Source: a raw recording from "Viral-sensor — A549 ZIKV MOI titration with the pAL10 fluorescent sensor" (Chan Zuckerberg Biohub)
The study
Live A549 human lung adenocarcinoma cells carrying the pAL10 fluorescent Zika-virus sensor were filmed on a Dragonfly confocal: one uninfected well and wells given Zika virus at MOI 0.2, 1 or 5, with 16 fields per condition. The collection is part of a viral-sensor timelapse effort.

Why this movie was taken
It is one field of well 04, the highest dose (MOI 5), not selected for what it shows. Left panel: pAL10 fluorescence (white). Right panel: label-free phase of the same field, one plane. From general knowledge, not the record, sensors of this kind are anchored in the endoplasmic reticulum and move into the nucleus once the viral protease cuts them. 100 frames, 30 min apart, 0 to 49.5 h after the first frame; time since infection is not recorded. 0.412 µm per pixel. Fluorescence is a projection that may not span the whole cell depth, shown with gamma 0.7 and fixed contrast; the brightest parts can saturate. Bleaching, drift and focus are uncorrected. Fields of one well can overlap, so they are not independent replicates.

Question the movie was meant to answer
Do the sensor's brightness and location, and the cells' shape and number, change over time at this virus dose, and if so when and in which cells?

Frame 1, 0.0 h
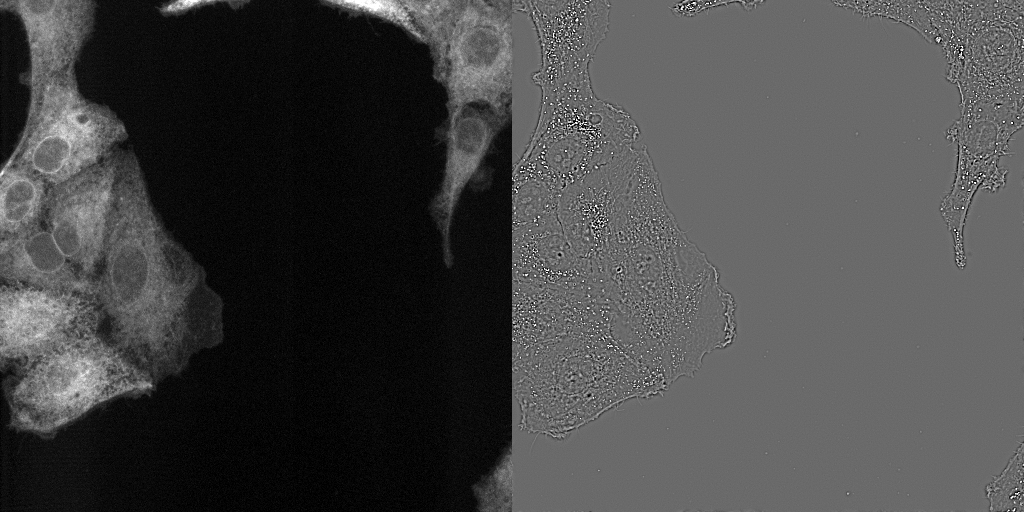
These A549 lung epithelial cells carry pAL10 on what looks like the endoplasmic reticulum: the sensor fills a fine cytoplasmic meshwork and rings the nuclei, as expected for a protein in ER membrane, which is continuous with the outer nuclear envelope. Zika virus, from other work, translates its genome at this same membrane as one polyprotein, which the viral NS2B-NS3 protease helps cut apart on the cytosolic side. A sensor tethered there should meet the protease early, and cutting would free the fluorescent part to enter the nucleus. Nuclear gain therefore reports viral protease activity, not viral entry or particle release.

At this first time point most cells appear to hold uncut sensor, because their nuclei are dimmer than the surrounding ER. The modest signal inside nuclei may come from ER above and below them in the projection, so it is not evidence of cleavage. Cells differ in brightness, most simply through unequal sensor expression, so each needs to be compared with itself over time.

The cells look healthy: they are flat and well attached, and one at the island's edge spreads a thin, ER-poor lamella with a ruffled margin into open substrate. Any infection has yet to show itself in sensor location or cell shape.

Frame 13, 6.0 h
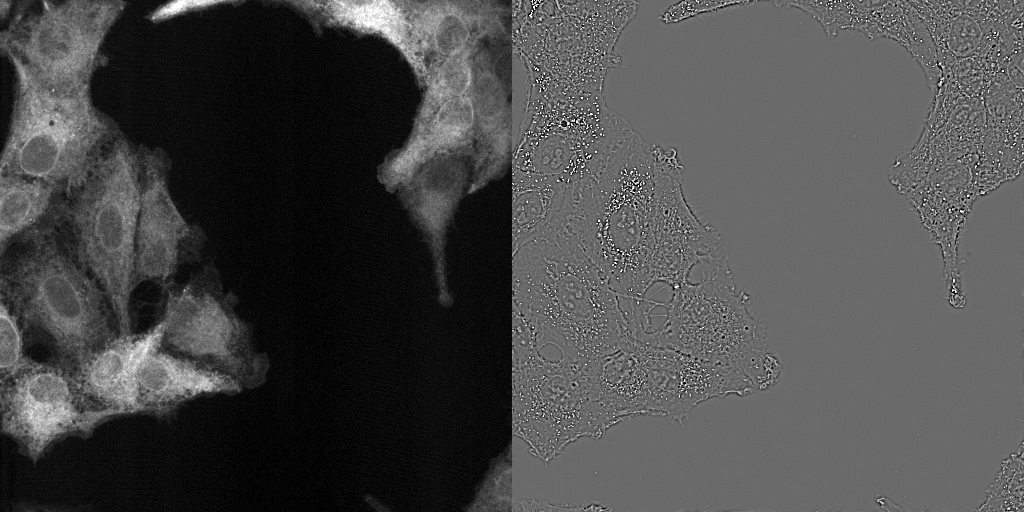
These A549 cells are still proliferating and moving, and pAL10 gives no convincing sign of cleavage. The broad cell at the island's edge keeps its dark nucleus until 4.5 h. By 5 h its nuclear outline is gone and its margin has pulled in; at 5.5 h it is a narrow body among retraction fibres, and by 6 h two smaller cells replace it, joined across a new gap by thin strands. That is mitosis: the envelope breaks down, the ER and sensor redistribute, and the cell divides. A cell in the opposite island has already pulled in by 0.5 h, with dark, mottled patches at its centre that are probably chromosomes excluding ER, and is two cells by 1 h. Two bright cells at the first island's base show the same dark centre on retraction fibres at 1.5 h and become several smaller ones by 2 to 3 h, so they divide too.

Mitosis could mimic the readout, since losing the dark nucleus here reflects envelope breakdown. Re-formed nuclei in the base cells are again rimmed, and their brighter interiors probably reflect compact, thicker cells. Dividing cells may be uninfected or early in infection.

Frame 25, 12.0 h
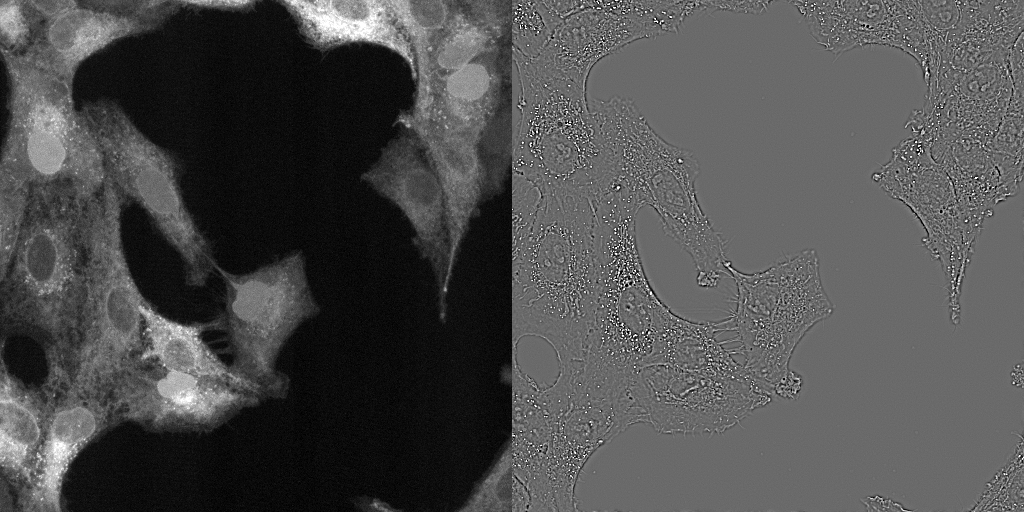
These A549 cells now give the first convincing sign of viral protease activity: pAL10 signal fills nuclei that are still in interphase. One compact cell at the island's base brightens inside its nucleus by 10 h. A cell higher in the same island, the edge cell and one in the opposite island follow clearly by 11 to 12 h. These nuclei now outshine most of the surrounding cytoplasm and lose their rim contrast, which overlying ER would not explain. The cells stay flat, with no rounding, so mitosis does not explain it either. NS2B-NS3 has probably cut enough sensor for the freed part to accumulate.

The switch is asynchronous. The base cell's immediate neighbour still has a rimmed nucleus, as do cells deeper in the island. The edge cell and the spindle-shaped cell, probably sisters from the earlier mitosis, both gain nuclear signal, the spindle cell more weakly, so division did not prevent infection.

Puncta gather around one still-dark nucleus from about 9 h; they could be vesicles or remodelled ER, and do not track cleavage. Cells remain attached and motile.

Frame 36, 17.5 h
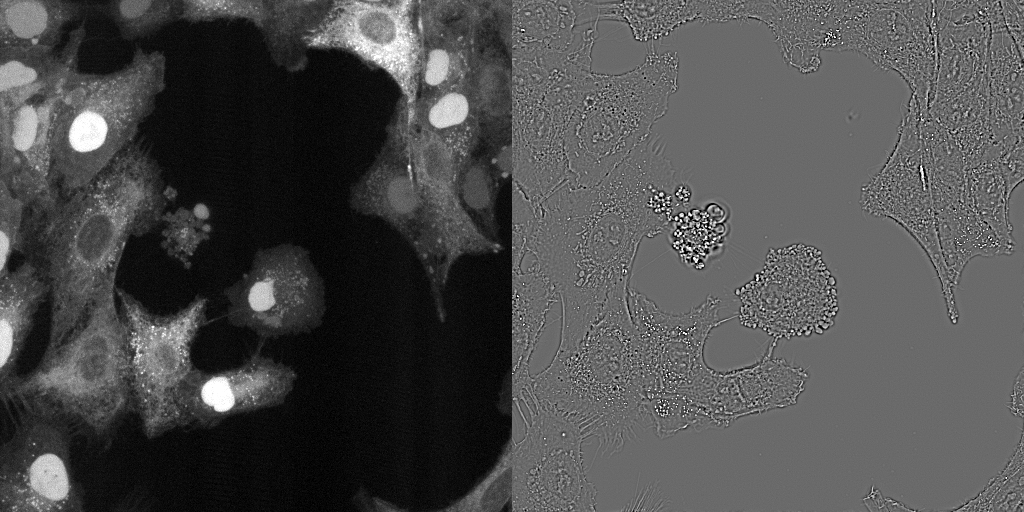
The infection readout is now spreading and deepening across these A549 cells, and the first cell dies. In the base cell, the upper cell of the same island and cells in the opposite island, nuclei brighten steadily while the cytoplasmic meshwork fades, as expected if NS2B-NS3 keeps releasing ER-held pAL10. The opposite island's tip cell probably begins to switch by 16.5 h. Holdouts remain, including the cell with perinuclear puncta, whose nucleus stays dark and rimmed.

The two probable sisters are the first to change shape. The edge cell's nucleus is indented by 14.5 h beside a rounded body, perhaps pushed aside by a perinuclear viral membrane compartment, as reported in other Zika-infected cells. The cell then retracts, and its surface is covered in small blebs by 16.0 h, though it stays attached with its nuclear signal intact. The spindle cell is still flat at 16.5 h, has collapsed and blebbed by 17.0 h with sensor spread through its body, and is a cluster of fragments by 17.5 h, suggesting apoptosis. Both had cleaved sensor hours earlier, but brighter nuclei sit in flat, attached cells, so nuclear intensity alone does not predict death.

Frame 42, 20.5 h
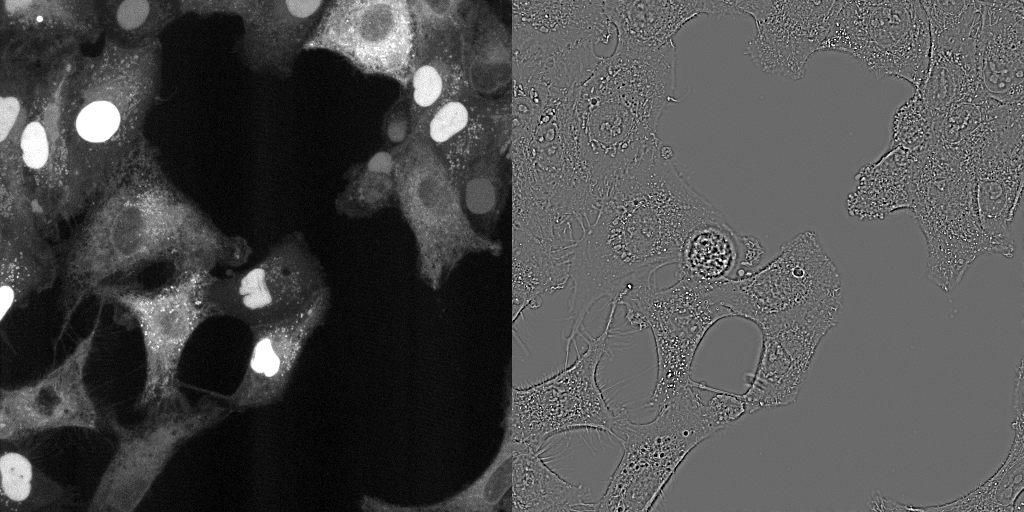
The edge cell is recovering. Its surface blebs disappear by about 19 h, and it re-spreads against the base cell while its nucleus stays full of cleaved pAL10 and becomes deeply cleft. It has probably restored its cortex and adhesion, so protease activity and blebbing need not mean imminent death. Its sister is dead: the fragments compact, lose sensor signal and become a rounded granular body against a neighbour that spreads toward it. That could be engulfment, but the body may simply lie on top.

Cleavage does not appear to block division either. The opposite island's tip cell, already weakly nuclear-positive, pulls in at 18.0 h, is compact by 18.5 h and gives two flattening cells whose re-formed nuclei outshine their cytoplasm by 20.5 h, as expected if freed sensor is re-imported. A holdout in the first island loses its nuclear rim and retracts on fibres around a dark central patch, probably entering mitosis. The cell with perinuclear puncta remains uncleaved.

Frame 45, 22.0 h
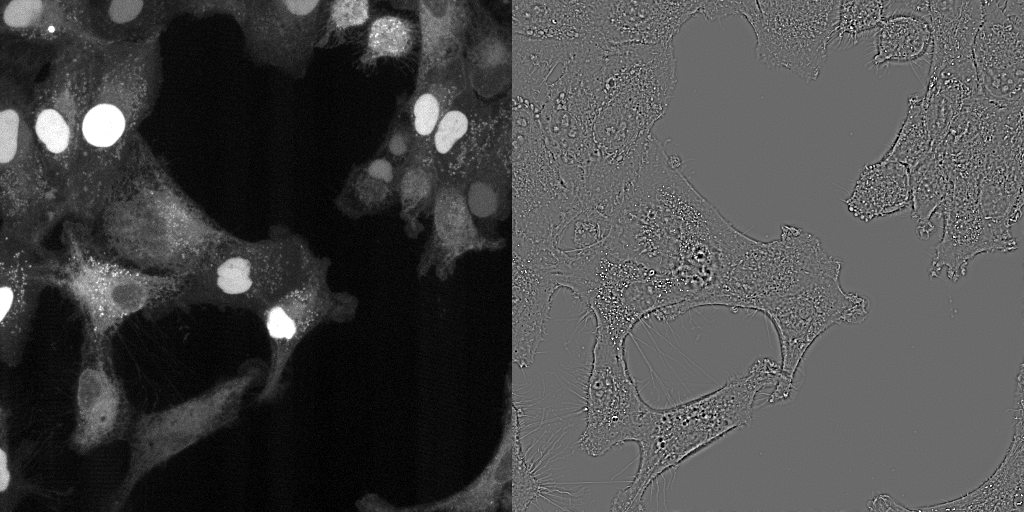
Uncleaved cells are dividing, and they provide a useful control. The holdout retracting on fibres was indeed in mitosis: its dark central patch, probably chromosomes excluding ER, gives way to two cells by 21 h, and the one that stays in view re-forms a dim, rimmed nucleus by 21.5 h. Mitosis alone therefore does not load nuclei with pAL10, which supports cleavage in the tip cell's brighter daughters. The opposite island's brightest holdout pulls in by 21.5 h, with a dark band that is probably its chromosomes, and is two rounded cells by 22 h. A second cell there retracts and probably divides too.

Cleaved cells stay attached. The edge cell's nucleus loses much of its deep cleft, so that deformation was partly reversible, probably as cell tension changed during spreading.

The dead sister's body loses its round outline and collapses to a small granular cluster by 22 h, as its neighbour closes up against the edge cell. Engulfment and digestion would fit, but so would simple disintegration. The base cell's old neighbour, now so crowded with puncta that it is the punctate cell of this island, retracts its lower tail, its nucleus still dark.

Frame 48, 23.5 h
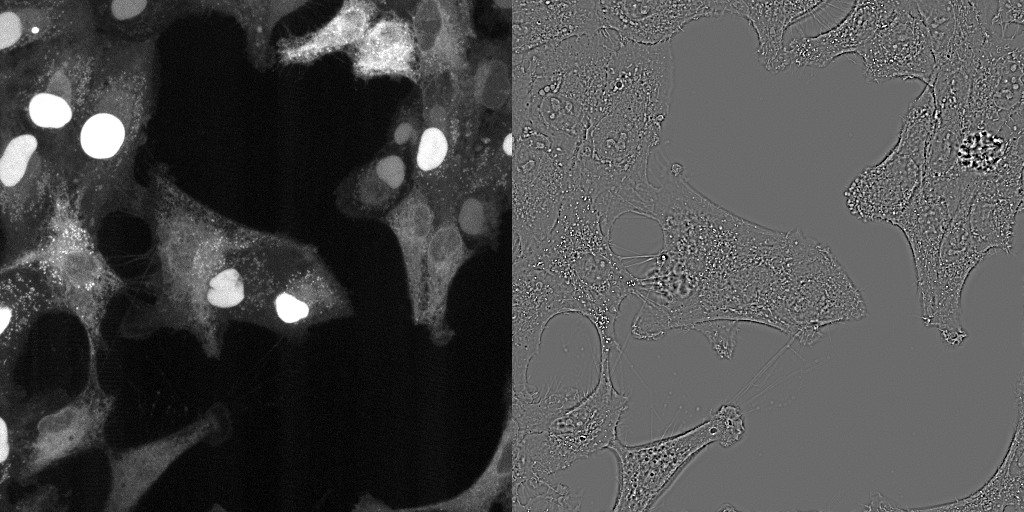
A second strongly nuclear-positive cell dies abruptly, this time in the opposite island. Between 22.0 and 22.5 h one of two neighbouring bright nuclei is lost: its pAL10 signal drops to a few faint specks, and a cluster of refractile fragments marks the site, compacting through 23.5 h. Apoptosis is likely; sensor loss probably reflects leakage or degradation. The adjacent positive cell survives, so similar cleavage still does not set the time of death.

Elsewhere cleavage deepens, with one upper nucleus in the first island brightening markedly. The bright holdout's daughters spread back out without loading their nuclei, and a neighbouring pair shows rimmed nuclei, extending the uncleaved-mitosis control.

The first island is also loosening: a gap opens beside the punctate cell, bridged by thin strands, and the lower elongated cell stretches, detaches from the edge-cell region and recoils. Motile tension could explain this without infection. The punctate nucleus loses contrast but does not outshine its cytoplasm, so cleavage remains unproven. The first dead cell's granular remnant persists, so complete digestion has not occurred.

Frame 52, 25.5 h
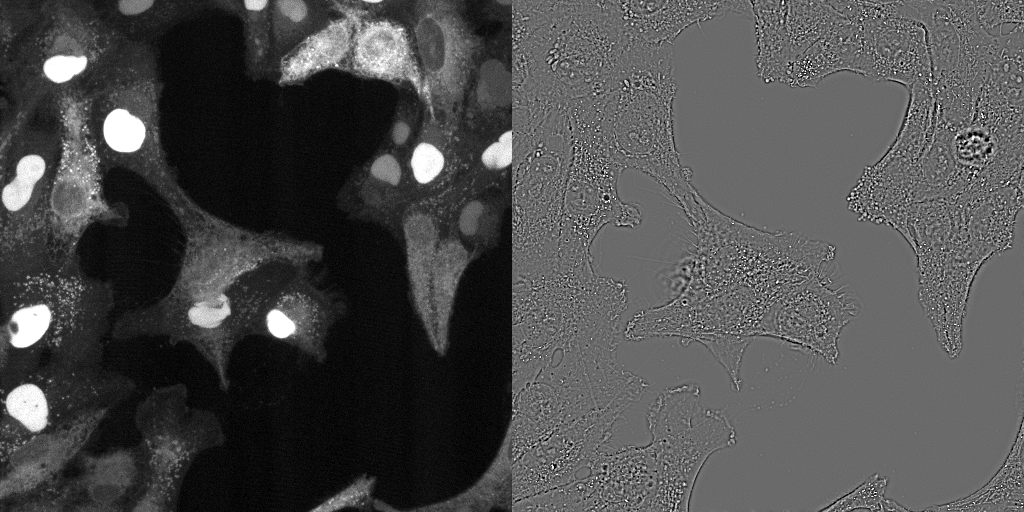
The lower elongated cell was entering mitosis, so its recoil was mitotic retraction and not simply motile tension as I suggested. It is rounded on retraction fibres at 24.0 and 24.5 h, and by 25.0 h a dim flattening cell occupies its place; by 25.5 h this probable daughter has a dark nucleus, not one loaded with pAL10, which again separates division from cleavage. Beside it a puncta-rich cell pushes a broad lamella into the freed space from 24.5 h. Its nucleus is not yet in view, so it should not be counted as a daughter.

The punctate cell remains a holdout. It breaks its bridging strands, pulls in its tail and side arm, moves toward the upper cells and pushes a small lamella into the gap by 25.5 h. Its nucleus is clearly dark and rimmed again, so the earlier loss of contrast was not cleavage.

The widening gap has smooth concave edges, suggesting contractile tension between remaining attachments. A cleaved nucleus against an overlapping neighbour creases more deeply, possibly from that load. In the opposite island, the lower pair's rims fade as their nuclei approach cytoplasmic brightness, a possible early switch, while the dead body compacts but persists.

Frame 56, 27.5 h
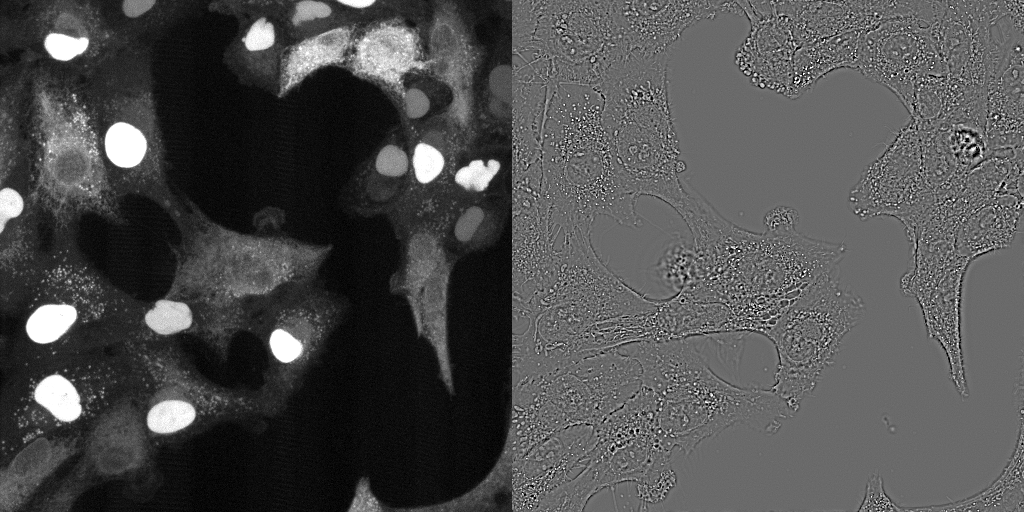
Strongly nuclear-positive A549 cells are still crawling and spreading, so pAL10 cleavage has not shut down their motility. One with a bright nucleus and scattered puncta advances into the lower gap behind a broad lamella. Its nucleus follows into view from 26.0 h, and by 27.5 h the cell nearly bridges to the edge-cell region. Cells at the left of the gap also spread across and meet the central cells, so the island's loosening is partly reversing, probably through protrusion and new contacts. Another positive cell, in the upper part of the opposite island, extends a ruffled lamella.

Nuclear deformation is again reversible: the deeply creased nucleus becomes nearly smooth, and a dark hole in a bright neighbour, perhaps an indentation, is gone by 26.0 h. Changing mechanical load would explain the first better than a fixed viral compartment.

The punctate cell flattens and spreads with its nucleus still dark, and its dimmer central neighbour, the cell that gathered perinuclear puncta early on, also shows a dim nucleus, so holdouts persist. The opposite island's lower cells narrow into a long tail without a clear switch, and the dead body remains.

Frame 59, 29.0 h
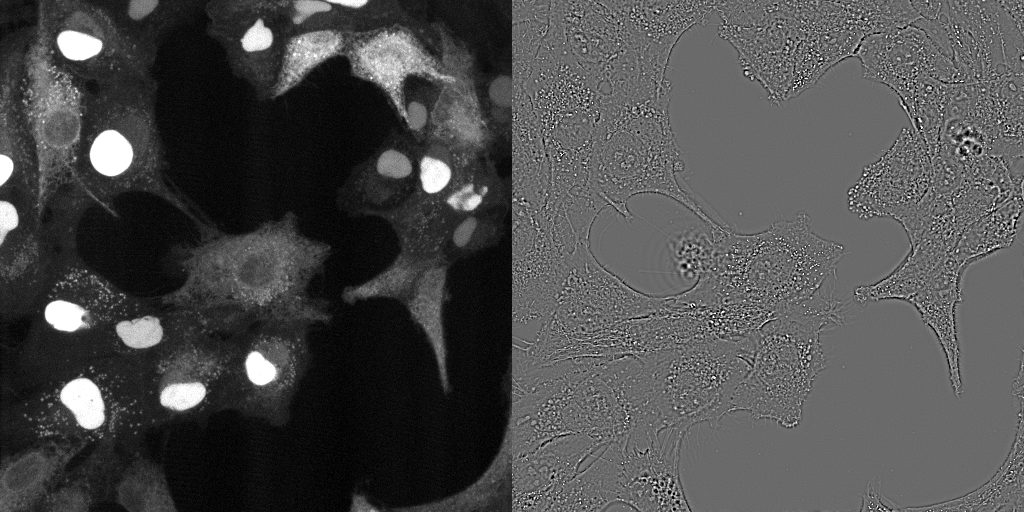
Strongly pAL10-positive A549 cells are re-closing the first island, again showing that protease activity leaves crawling and adhesion intact. The advancing cell with the bright nucleus meets the central cells, and the lower gap between them shrinks stepwise until it is closed by 29.0 h. Below them, a dim cell retracts and opens new substrate.

Cleaved nuclei keep changing shape. One develops a dim notch at 28.0 h, looks smooth at 28.5 h and has a dark hole at another edge by 29.0 h; its neighbour re-creases. Such shifting indentations suggest fluctuating local load. In two lower cells, however, a sensor haze lies against a flattened or concave nuclear face, perhaps crowded ER or a viral membrane compartment. A lobed nucleus in the opposite island becomes patchy by 29.0 h, possibly early nuclear damage, though no rounding accompanies it.

Holdouts remain: the central cell's nucleus is now plainly dim and rimmed, and the punctate cell narrows, trailing a thin process. In the opposite island, the tailed cell extends a new arm into open substrate.

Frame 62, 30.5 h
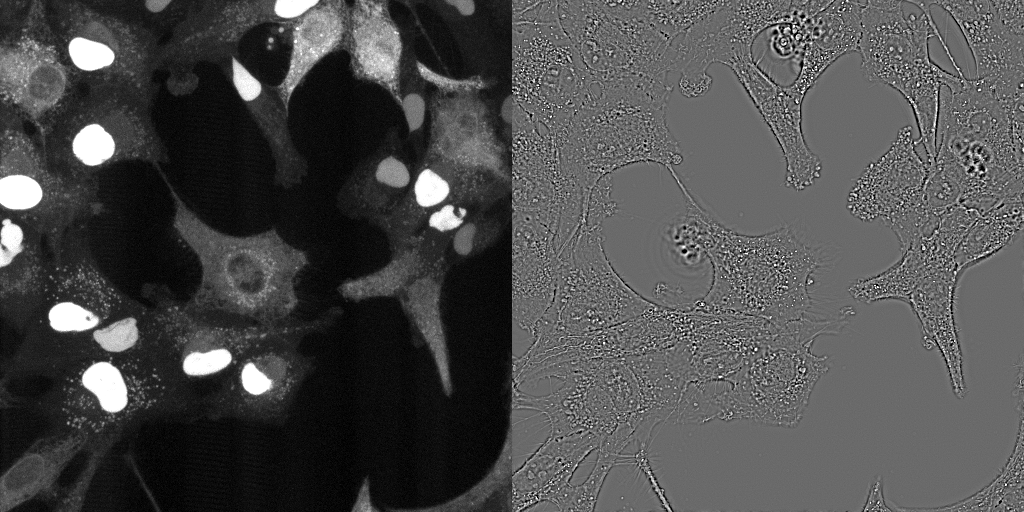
A strongly pAL10-positive A549 cell invades open substrate, so extensive cleavage still leaves protrusion and nuclear transport working. This upper cell sends out a narrow, club-ended process by 29.5 h and lengthens it through 30.5 h. Its bright nucleus follows and tapers, probably squeezed by the narrow cell body. Behind it, a moderately bright nucleus disappears by 30.0 h where a refractile granular cluster with faint sensor specks appears. That is probably a rapid death, though a dead body could have drifted in.

The central holdout withdraws from the gap's edge, keeping a taut strand to its upper neighbour, and its nucleus becomes more sharply rimmed and mottled. It remains uncleaved; the mottling could be nucleoli or early chromatin condensation. The punctate cell also stays uncleaved as it pulls in its long processes.

The patchy nucleus persists without rounding, and a second cleaved nucleus becomes lobed and holed. Both lower cells keep their sensor haze in the nuclear concavity, favouring a stable perinuclear compartment.

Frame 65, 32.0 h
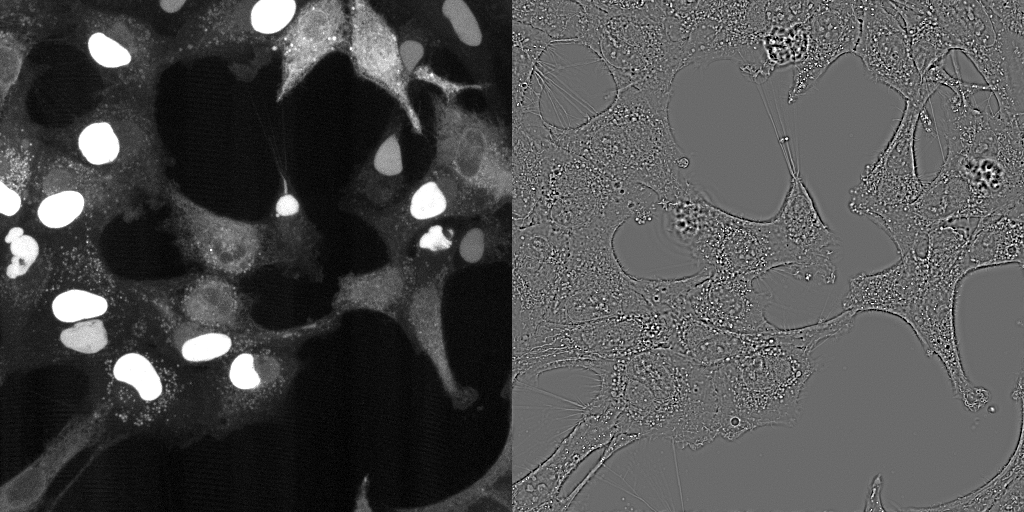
The central holdout has divided, so its mottled nucleus at 30.5 h was most likely chromatin condensing in prophase. By 31.0 h it is two small rounded bodies on retraction fibres; both flatten through 31.5 h, and by 32.0 h the daughters have dim nuclei with a perinuclear rim, clearest in the lower one. At this late time pAL10 is still largely uncleaved in this lineage, from lack of infection, a late start or weak protease activity.

The invading cleaved cell leaves the upper island altogether. Its front reaches the upper daughter by 31.5 h, and by 32.0 h its rear has recoiled, leaving thin strands and a small, compact, rounded nucleus. The front still spreads, so squeezing of the nucleus in the narrow rear is likelier than pyknosis, but death is possible.

A thin process joins the two islands from 31.0 h. One holed nucleus becomes smooth again, whereas the strongly lobed one at the island's far side stays lobed.

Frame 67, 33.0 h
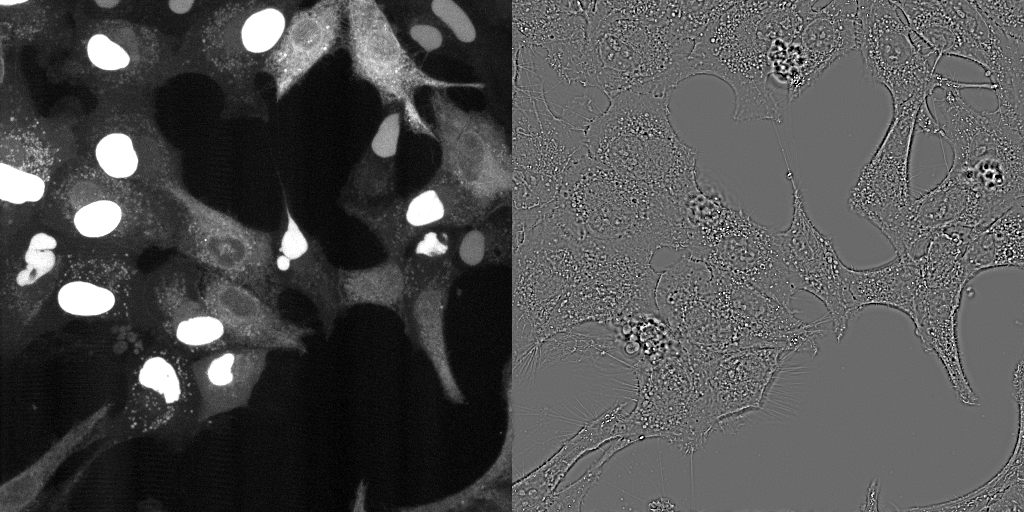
A moderately nuclear-positive A549 cell dies within an hour, and the intermediate step is visible. At 32.5 h its pAL10 has spread from the nucleus through a shrunken cell body, leaving a small, brighter nuclear remnant; by 33.0 h only faint rounded bodies remain beside a refractile, blebbed cluster. Loss of the nuclear barrier followed by fragmentation suggests apoptosis. Mitosis would also release nuclear sensor, but no daughters form. Its brighter neighbours survive, again separating nuclear intensity from time of death.

Next to the death, the lower cell with the notched nucleus retracts on fibres as its cytoplasm brightens. Thickening could explain this, but so could early nuclear leakage.

The invading cell's nucleus stretches and moves forward as its front joins the opposite island, making pyknosis less likely. A small bright body beside it may be a nuclear fragment, perhaps from squeezing. The thin, puncta-bearing process between the islands has withdrawn; it was already there while the daughters were rounded in division, so it probably belonged to the positive cell beneath them. Both daughters' nuclei remain rimmed and uncleaved.

